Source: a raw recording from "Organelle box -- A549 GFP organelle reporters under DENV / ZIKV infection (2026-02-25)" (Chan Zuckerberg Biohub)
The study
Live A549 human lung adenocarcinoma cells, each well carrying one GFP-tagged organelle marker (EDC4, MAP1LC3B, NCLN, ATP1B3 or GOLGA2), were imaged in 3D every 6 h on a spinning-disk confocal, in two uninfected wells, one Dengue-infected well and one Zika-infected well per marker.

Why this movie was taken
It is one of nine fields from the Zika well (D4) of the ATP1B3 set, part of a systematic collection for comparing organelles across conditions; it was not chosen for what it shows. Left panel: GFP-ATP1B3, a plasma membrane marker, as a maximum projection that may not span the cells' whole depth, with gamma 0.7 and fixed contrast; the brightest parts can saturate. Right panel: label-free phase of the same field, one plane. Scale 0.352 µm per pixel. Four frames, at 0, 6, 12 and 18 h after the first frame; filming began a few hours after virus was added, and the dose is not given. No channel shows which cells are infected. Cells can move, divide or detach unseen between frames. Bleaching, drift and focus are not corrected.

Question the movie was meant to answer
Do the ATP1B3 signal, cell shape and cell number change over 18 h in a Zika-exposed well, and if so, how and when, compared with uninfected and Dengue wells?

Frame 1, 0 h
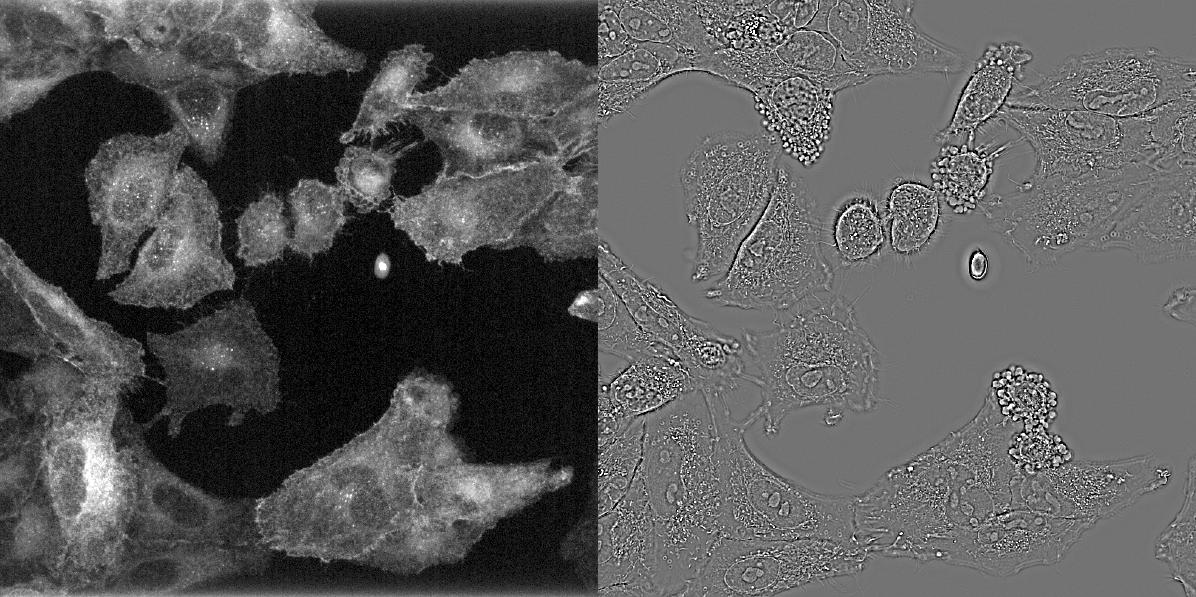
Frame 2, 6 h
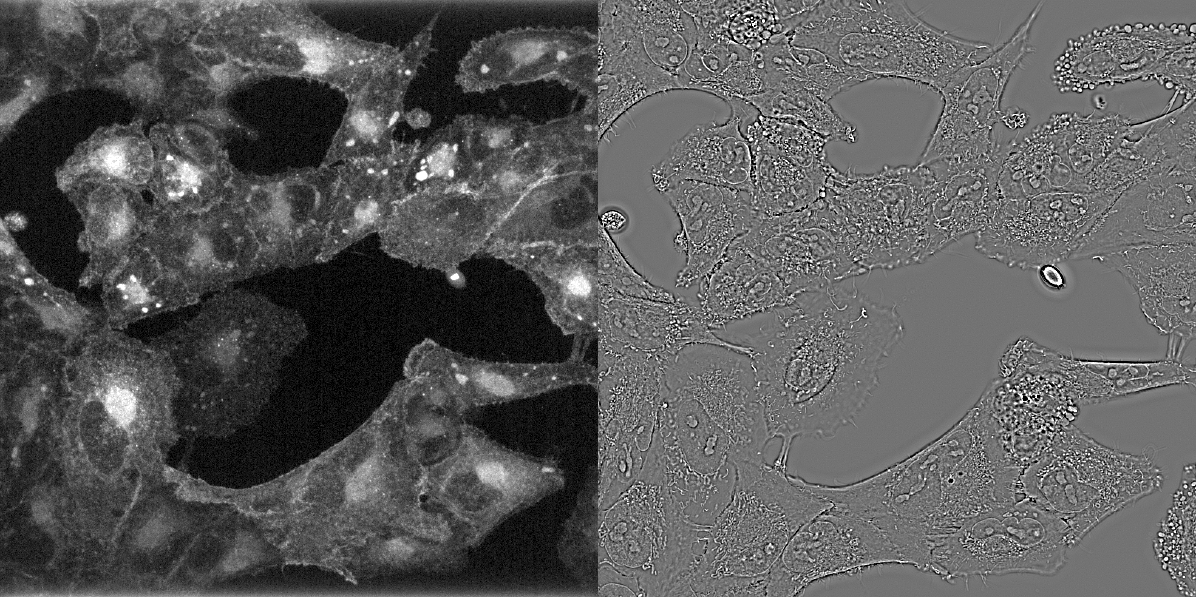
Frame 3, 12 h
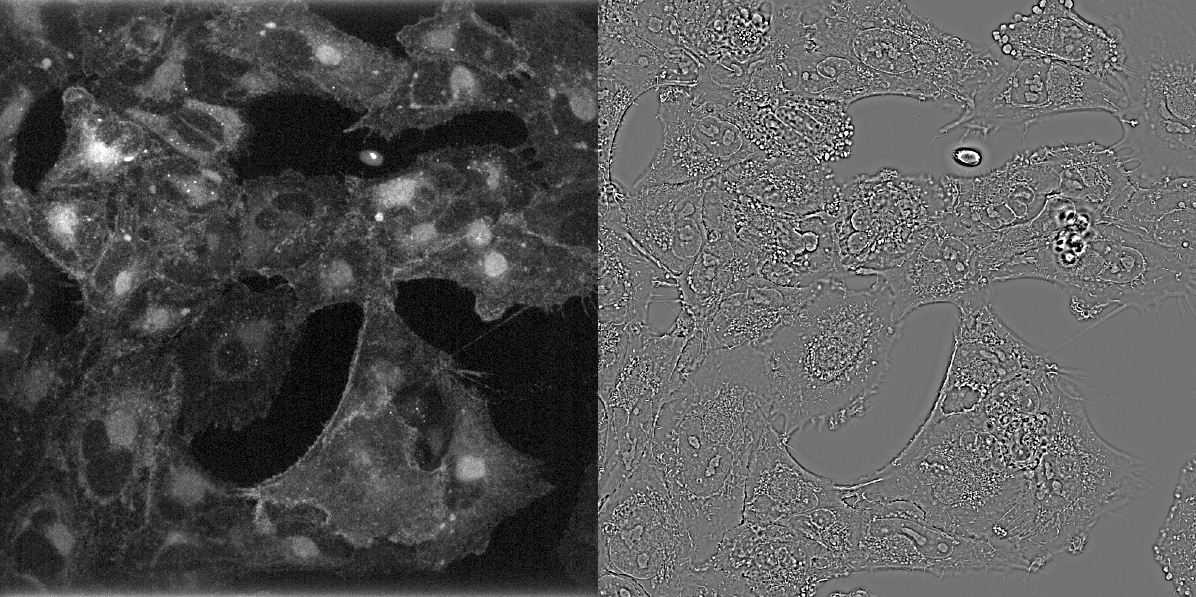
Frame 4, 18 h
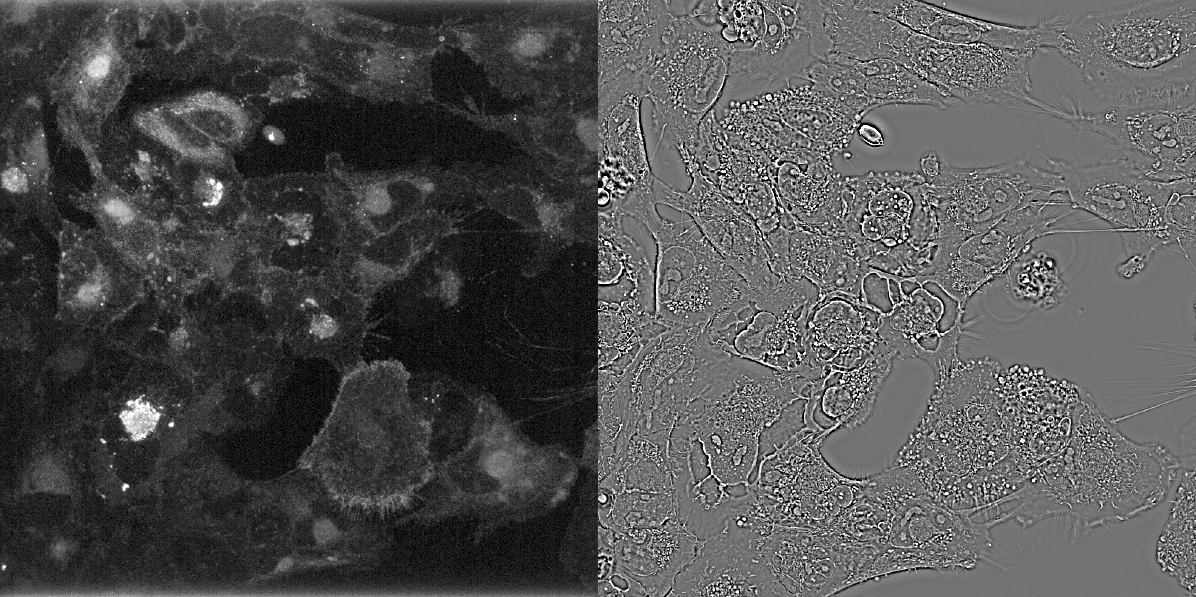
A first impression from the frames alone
Large clear, scalloped lobes lack a matching bright ATP1B3 rim. Phase shows clear lobes with sharp borders around rounded cell centres, but ATP1B3 shows only central clusters with no bright rim on the lobes. At 0 h a small-blebbed cell in the same field had its blebs clearly outlined. The lobes may therefore be ER-derived vacuoles, plasma membrane blisters already depleted of the pump, or gaps left by retracting cytoplasm. The depleted-blister option is worth testing because losing pump would impair volume control and could itself promote swelling; that causal link is a guess. The maximum projection and overall dimming could also hide a faint rim.

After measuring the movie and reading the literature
Clear lobes beside a nucleus, probably internal vacuoles
At the last time point a few cells in a Zika-exposed well carry large clear compartments, in one well-checked cell lying beside the nucleus; the surface-pump marker hardly outlines them, but in these dimmed cells that does not show that surface blisters have lost the pump.

No membrane, ER, dextran or infection label exists here, and raw slices are not available, so what the lobes are remains an inference. My check of nuclear contact succeeded in one of four bodies, was unresolved in one, and failed in two.

By 18 h the field holds large, smooth, sharply walled compartments not seen six hours earlier. I outlined ten; the six in the overlap with a second field of the same well were found there again. They are real.

They do lack a bright ATP1B3 rim, but a faint average excess exists (2.6 units against a null of 0 +/- 1.25); four of ten exceed their own null and three show none. In the repeat image the wall is brighter than the interior in four of six, slightly, and dimmer in two. Whole-field GFP had fallen from 53 to 23.5, which two uninfected fields did not show. One dim cell lacks a rim even at its ordinary edge, while a bright cell has one. So a missing rim does not identify a pump-depleted blister. The 0 h comparison rests on one cell, whose blebs are optically dense, unlike the lobes.

In the lower-left cell, nucleoli followed from 6 h to 18 h and a GFP-dark hole found without using phase (82% within the outline, none within lobes, at one threshold) say that four lobes border the nucleus. That fits vacuoles inside the cell better than surface blisters. The contact fractions of about three quarters are partly circular, since I drew the outlines along lobe walls. Lobes hold 20-30 units of GFP, against 6.7 in a small true gap at 12 h, so they are not open gaps through the whole depth. The projection matters: a neighbour's thin edge above or below could supply that GFP and hide either a dark lobe or a faint rim, and the phase is one plane. Three of ten lobes, and one Dengue lobe, are dimmer than their surroundings.

One Dengue field shows clear vacuoles of all sizes around two nucleus-like bodies; two uninfected fields show none by eye. With one Zika well and few cells, I cannot attribute lobes to infection.

I put intracellular vacuoles at 65%, ER origin at 40%, gaps at 20% and blisters at 10%. Nothing tests whether pump loss causes swelling. Zika-induced vacuoles are already described in PMC9555206 (opened), which also summarises the ER-vacuole paper I could not open. Little is left as new.

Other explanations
(1) Extracellular gaps from retraction, spanned by a neighbour's thin edge above or below: about 20%. For: phase polarity like the empty gap, strand-like walls, a true gap near lobe A at 12 h. Against: lobe GFP 20-30 against 6.7 in a small true gap; E-H border a nucleus. Not excluded, especially for A, C, D, H.
(2) Endolysosomal or other non-ER vacuoles: about 25%, within the 65% for intracellular vacuoles. Surface-derived vacuoles could carry some pump and explain the partial rims at B, E and F.
(3) Pump-depleted surface blisters: about 10%. For: sharp convex shape, weak rim, real field-wide dimming. Against: E-H border a nucleus; lobe GFP is not generally below its surroundings (dimmer in 3 of 10); one dim cell's ordinary edge also lacks a rim, so absence does not discriminate. Not excluded for lobes at the other cells.
(4) Imaging or reconstruction artefact: about 5%. Against: 6 of 10 re-register in a separate image.

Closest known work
Nearest opened: PMC9555206 (passages): Zika-induced vacuoles in neural progenitors (217 of 247 infected cells), and a summary of massive ER vacuolization in Zika-infected epithelial cells, fibroblasts and astrocytes. Same: large vacuoles in a Zika culture. Differs: cell type, electron microscopy, confirmed infection, no pump marker.
PMC7697661 (opened, passages): small autophagic vacuoles in Zika-infected neural progenitors; cites Monel et al. for ER origin.
PMC5470047 (Monel et al. 2017): tried, not in the open collection; known only through the two papers above, so whether it used A549 cells is unchecked.
PMC7508361 (abstract opening only): Zika in muscle cells, caspase-independent effect.
PMC7363852 (opened, no search word matched; abstract read): Na+/K+-ATPase inhibitors block Zika replication.
PMC10264389 (abstract opening only): outer nuclear membrane swelling on ER stress, no virus.
Left as new: at most the pump-marker view of such lobes in live A549 cells, without membrane identity.

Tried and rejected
Strict lobe detector: low recall (at most 3 of 10) and missed DENV_2. Bleb centre-versus-ring metric: fails on the lattice visible by eye. Synthetic rim injection: 10 units injected raise the metric by only about 6.5, so a faint rim can be missed. Nuclear contact fraction: partly circular, and 0.03 and 0.00 in two other bodies. GFP-hole segmentation: merges into the background at thresholds 21 and 23, so it supports one nucleus at one threshold only and fails for the centre cell. DENV: GFP is 25.6 over the foam and 22 over lamella, but 15.9 over one lobe and 17.4 in a dark hole, so some DENV lobes are dimmer than their surroundings, unlike E-H.

